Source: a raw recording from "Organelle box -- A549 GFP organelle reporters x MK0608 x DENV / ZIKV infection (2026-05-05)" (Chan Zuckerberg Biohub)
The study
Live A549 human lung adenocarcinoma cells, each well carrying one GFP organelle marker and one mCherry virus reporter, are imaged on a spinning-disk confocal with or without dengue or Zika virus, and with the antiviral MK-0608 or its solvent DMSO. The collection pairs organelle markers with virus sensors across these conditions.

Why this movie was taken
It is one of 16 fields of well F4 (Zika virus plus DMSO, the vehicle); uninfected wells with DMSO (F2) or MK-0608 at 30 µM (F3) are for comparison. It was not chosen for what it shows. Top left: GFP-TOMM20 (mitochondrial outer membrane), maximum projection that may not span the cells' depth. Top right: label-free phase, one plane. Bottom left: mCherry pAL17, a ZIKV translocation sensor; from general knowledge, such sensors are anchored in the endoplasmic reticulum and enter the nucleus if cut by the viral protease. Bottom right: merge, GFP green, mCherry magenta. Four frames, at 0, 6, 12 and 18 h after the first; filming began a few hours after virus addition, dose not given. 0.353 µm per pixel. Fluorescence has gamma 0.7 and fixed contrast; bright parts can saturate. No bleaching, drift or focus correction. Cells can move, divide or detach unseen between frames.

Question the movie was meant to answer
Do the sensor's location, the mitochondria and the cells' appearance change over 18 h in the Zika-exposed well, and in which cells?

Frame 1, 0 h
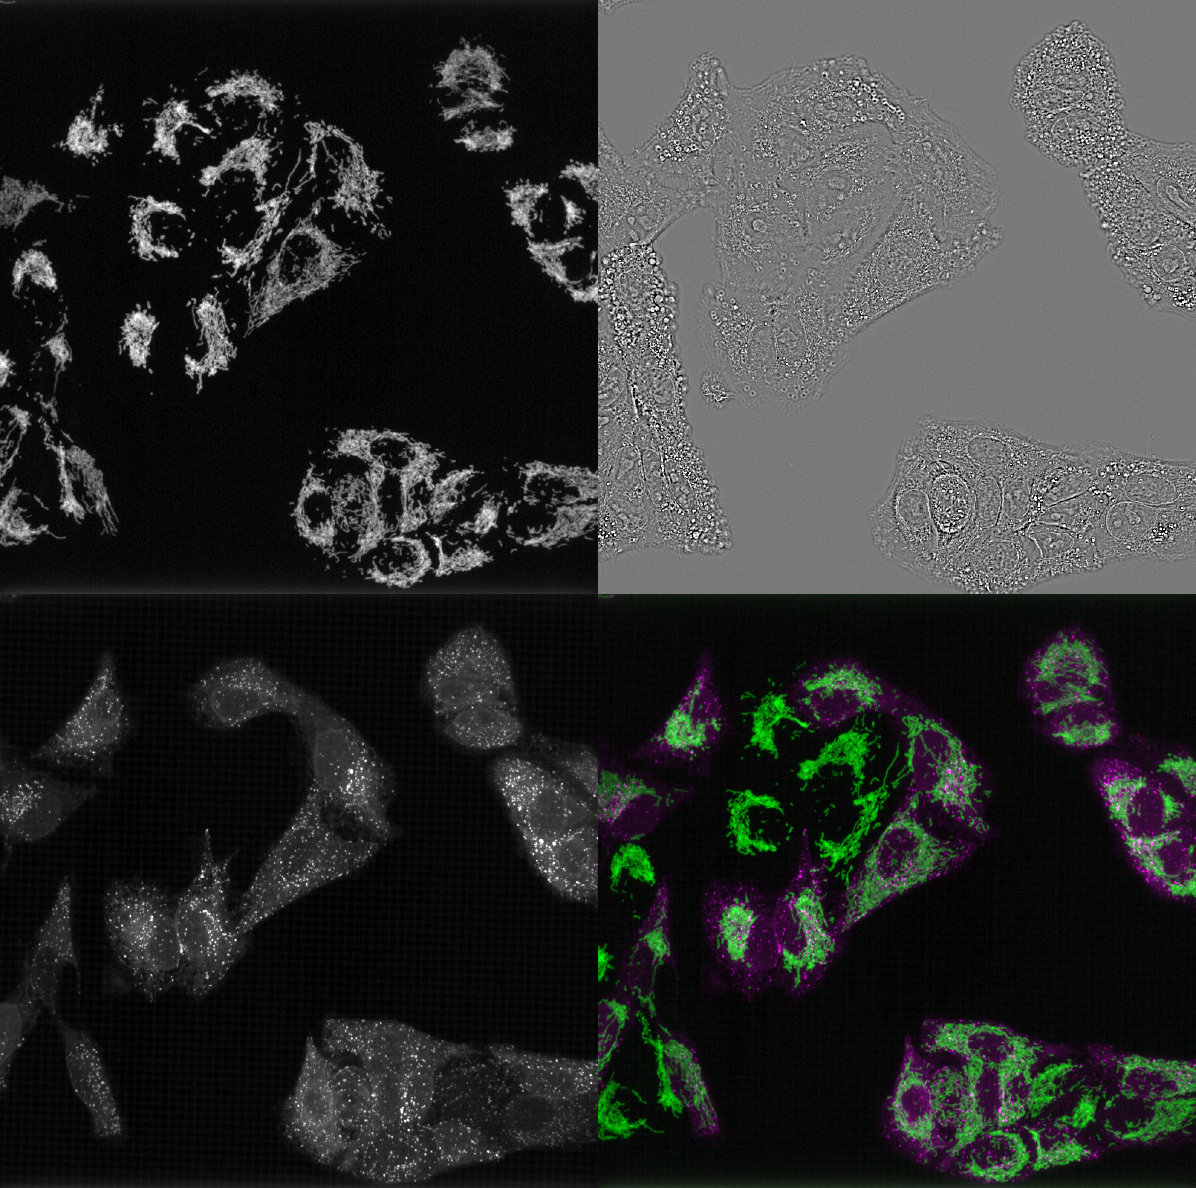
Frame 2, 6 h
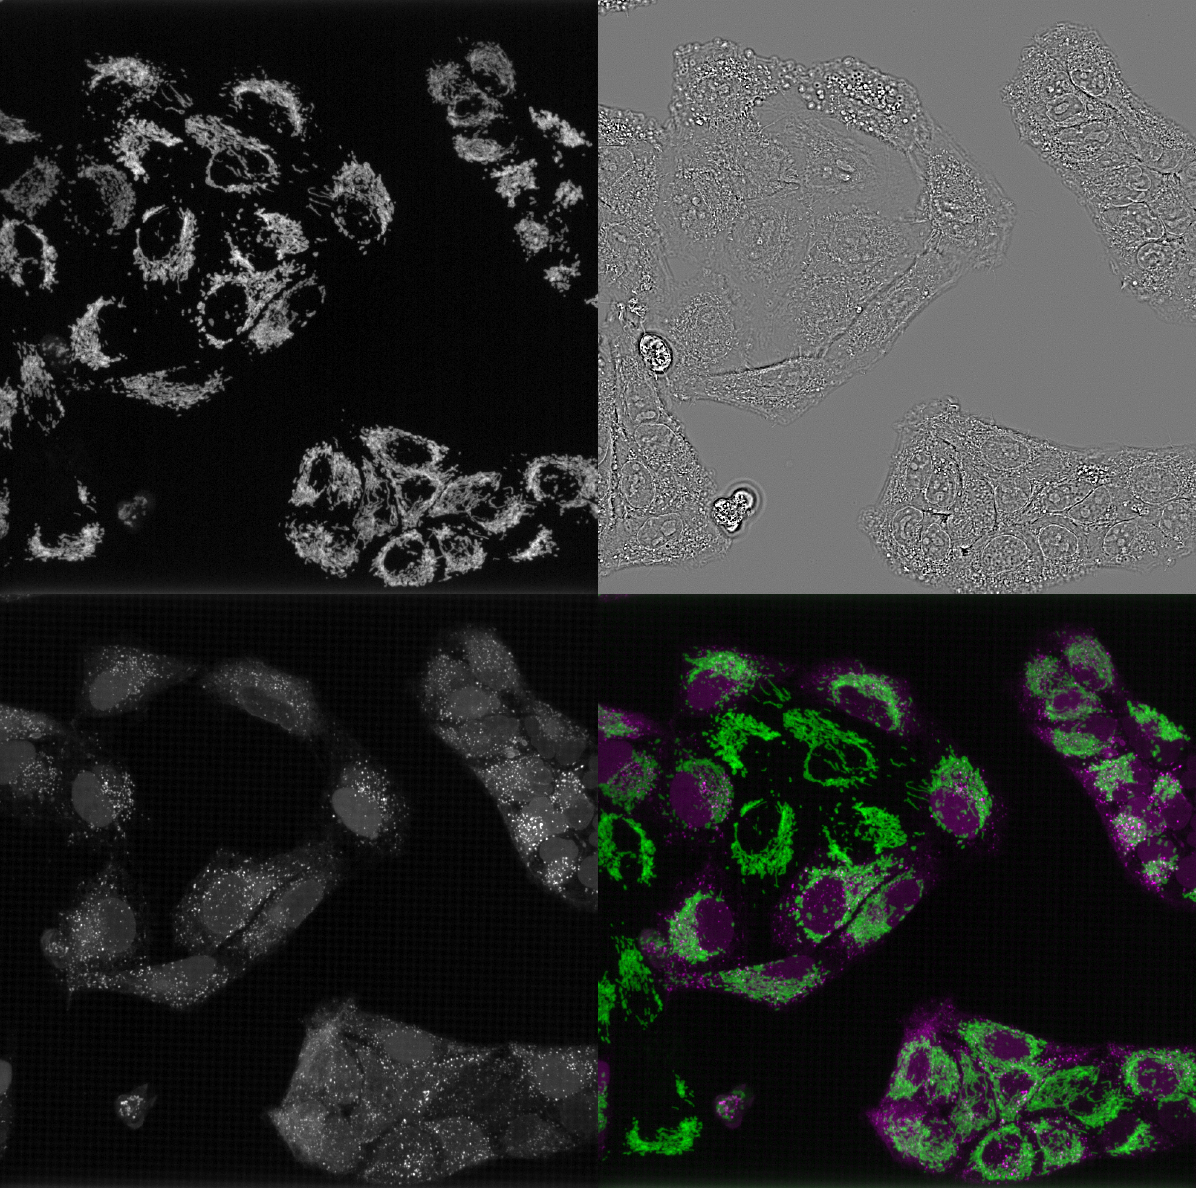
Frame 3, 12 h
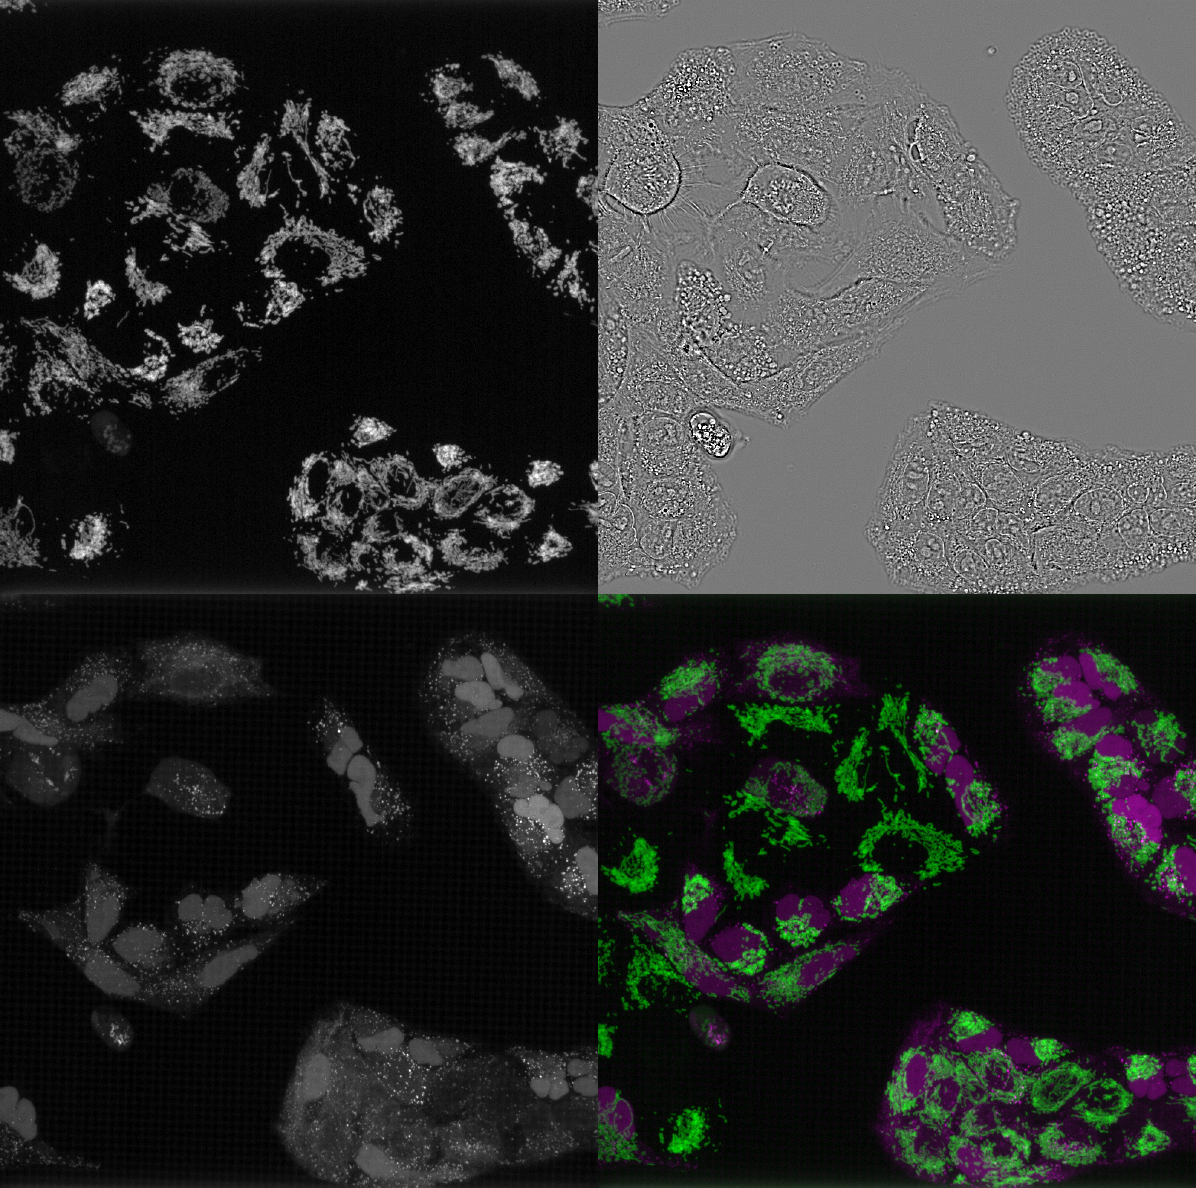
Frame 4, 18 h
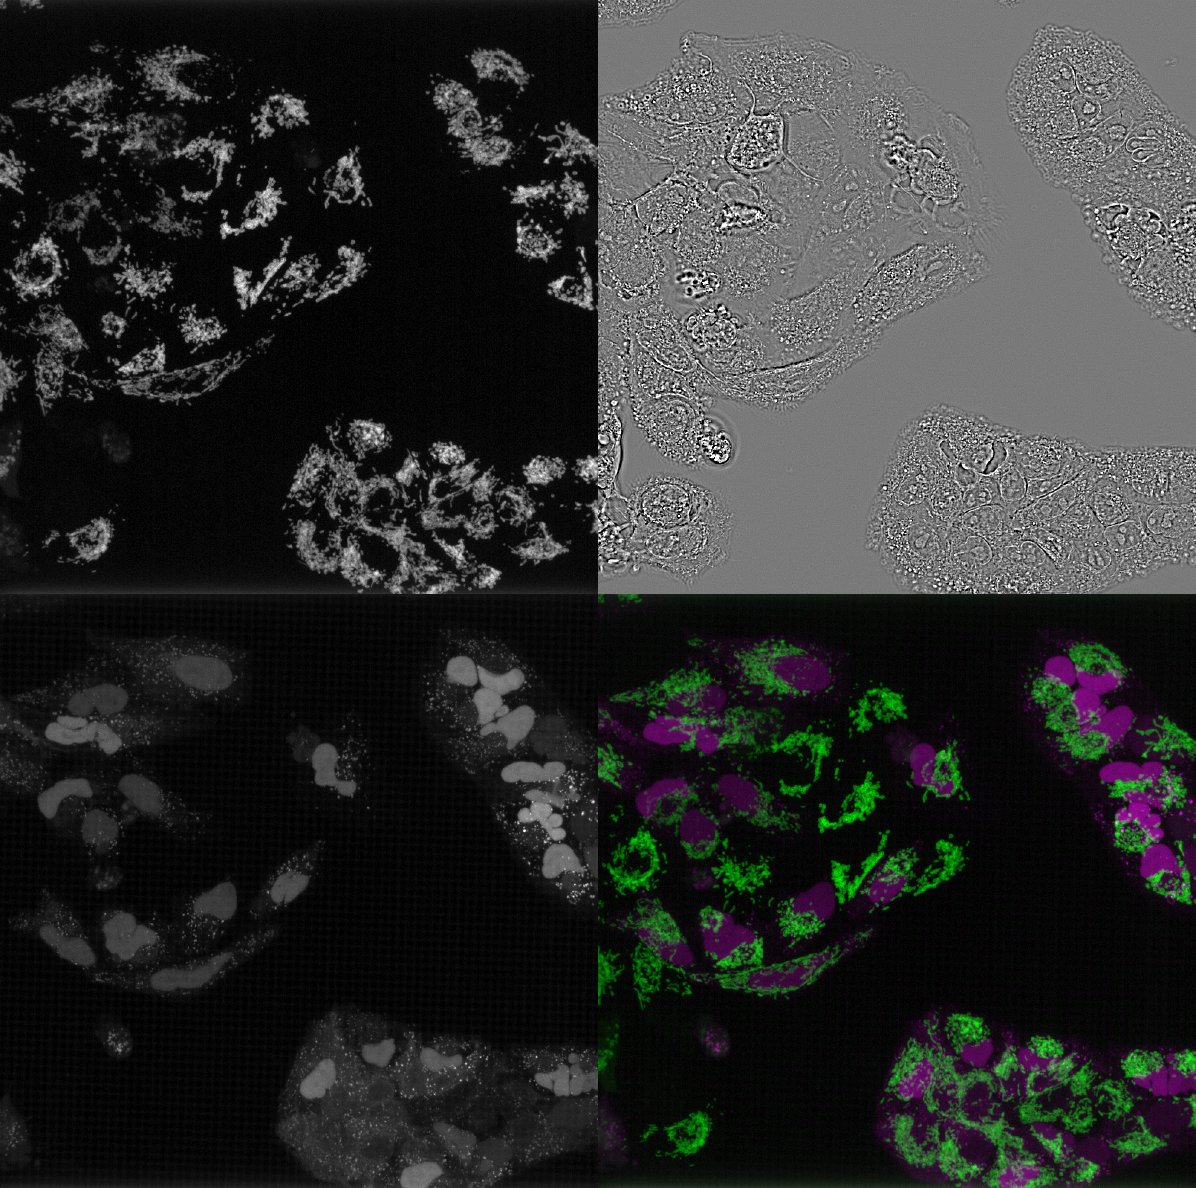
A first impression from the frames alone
Switched nuclei become notched or kidney-shaped, with mitochondria compacted beside them. Frames: as mCherry fills these nuclei, their outlines become lobed or kidney-shaped, and TOMM20 contracts from a spread network to compact masses next to them. Uninfected fields were described as keeping smooth nuclei and spread networks. Knowledge: flaviviruses build juxtanuclear replication sites from ER membrane, with cytoskeletal rearrangement. Inference: an unlabelled membrane mass or a contracting cytoskeletal cage may indent the nucleus and displace or trap mitochondria. The alternatives are a softened lamina, pressure from vacuoles, or overlapping neighbouring nuclei.

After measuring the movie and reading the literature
Some Zika-exposed nuclei become dented beside clustered mitochondria
In a Zika-exposed well, some nuclei that had filled with the infection sensor were bean-shaped or lobed at 12 to 18 hours, often next to a mass of mitochondria, a shape already published for Zika's replication compartment.

The tests that would settle this could not be run: no ER, viral, DNA, lamina or cytoskeletal label, no z-stack, and no infected well with the antiviral. My matched measurement of nuclear shape in uninfected cells failed its positive control, and the automatic solidity count did not rise with time: below 0.90 in 7 of 16 objects at 6 h and 17 of 42 at 18 h over two fields. Both counts are contaminated, early by cytoplasm and late by touching nuclei, so the shape change rests on inspection.

What is seen: in the upper-right island, sensor-filled nuclei look oval at 6 h and notched, kidney- or clover-shaped at 12-18 h. Two separated nuclei in the central island show the same without touching neighbours. Lobed switched nuclei also appear in a second field of the same well; the third Zika field overlaps the first. At 18 h 25 of 42 objects were not below 0.90, so it is some switched nuclei, not all. In 3 uninfected fields I saw no comparable set, by eye. Some lobed or clustered nuclei in the second field preceded switching. Nuclear area fell in the main movie but hardly in the second field.

Mitochondria: TOMM20 was higher inside the concavity than around it in 20 of 29 low-solidity nucleus-frames, but this leans on one frame (6 of 6); the second field gave 10 of 16, and two objects in the showcase island went the other way at 18 h. The claimed contraction from a spread network is not supported: coverage hardly changed in the upper-right island, the footprint rose in the second field, and masses were already one-sided at 6 h. Fragmentation appeared in 2 of 3 infected regions.

Cause is untested. The best fit is Zika's ER-derived replication compartment: in astrocytoma cells it lies against a typically bean-shaped nucleus (PMC8699624), and in A549 cells about 80% of Zika-infected cells cluster replication vesicles on one side of the nucleus, with mitochondria condensing on such clusters in West Nile infection (PMC13288479). Stress-related softening, overlap in projection and the greater visibility of filled nuclei remain open. A maximum projection can also place mitochondria beside or over a nucleus falsely.

Verdict: a dented nucleus beside a perinuclear mass is real in individual cells and already in print; the compaction claim fails, and what might be new, several lobes or softening, is not established. The archive's SEC61B wells with DNA or lamina staining would be the next test.

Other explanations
1) Shrinkage or a softened envelope in stressed cells, so that existing organelles imprint the nucleus. For: several lobes, smaller area in the main movie, rounded or detached cells elsewhere. Against: area barely fell in F4_10; many lobed cells stay attached with nucleoli. About 20%, and may act together with the compartment. 2) Crowding, touching or overlapping nuclei, including by projection. For: crowded island; some low-solidity objects are merged nuclei. Against: two separated lobed nuclei, and nuclear outlines in single-plane phase. About 8% as the main cause. 3) Visibility: filled nuclei are simply easier to outline, and A549 nuclei are sometimes lobed anyway. Against: filled, visible nuclei at 6 h looked mostly oval. About 7%; not excluded because the matched measurement failed. 4) Vacuole pressure. For: bubble-like bodies in phase in some cells. Against: the clearest dents hold granular material and mitochondria. About 5%.

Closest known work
Nearest: PMC8699624 (passages opened): Zika in SNB19 astrocytoma cells; most ER condenses by 24 h into a toroidal or spherical compartment beside the nucleus (79% of infected cells), and 'the nucleus is typically distorted into a concave bean-like shape adjacent to the viroplasm'. Same: dented nucleus, rounded or ring-like neighbour, similar time scale. Differs: other cell line, ER and viral stains, no mitochondria found by my search terms. PMC13288479 (passages opened): A549 cells; about 80% of Zika-infected cells have replication vesicles on one side of the nucleus at 24 h; vimentin cage by 30 h; most mitochondria condensed on the cluster by 30 h, shown for West Nile virus. Same: cell line, one-sided compartment, mitochondria. Differs: fixed cells, sister virus for mitochondria, nuclear dent not found in the passages searched. PMC7381349 (passages opened): mitochondria stained for TOM-20 fragment in Zika-infected retinal cells. PMC13517270 (passages opened; abstract): Zika NS3 drives a compartment-like structure; the compartment lies beside the nucleus. PMC10766649 (abstract only): SUN2, cytoskeleton and flavivirus replication organelles. PMC9640912 (abstract only): protease-released ER reporter for live dengue imaging. Left as new: at most the live pairing of sensor switching, TOMM20 and nuclear shape in Zika-exposed A549 cells, and the multi-lobed outlines; none of this is established here.

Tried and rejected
A first segmentation mixed cytoplasm with nuclei; not used. Seeded radial tracing failed its positive control: it smoothed visibly lobed nuclei to solidity 0.90 or more, so its shape values are not used; its mitochondrial polarity (infected 6 h 0.46, main 18 h 0.45, uninfected 0.35 and 0.27) depends on those outlines and shows no rise with time. The solidity count of a check does not separate 6 h from 18 h and is reported as against. Projection: GFP is a maximum projection that may not span the cells, so mitochondria above or below a nucleus can appear beside or over it and could raise or lower the notch signal; the mCherry projection is not stated, and overlap in depth could make one outline from two nuclei. Phase is one plane and supports the outlines only where clear. Six-hour gaps and the display gamma do not create a notch but prevent following one nucleus. A folder 'other3' on disk could not be tied to a named field; its numbers are not used.

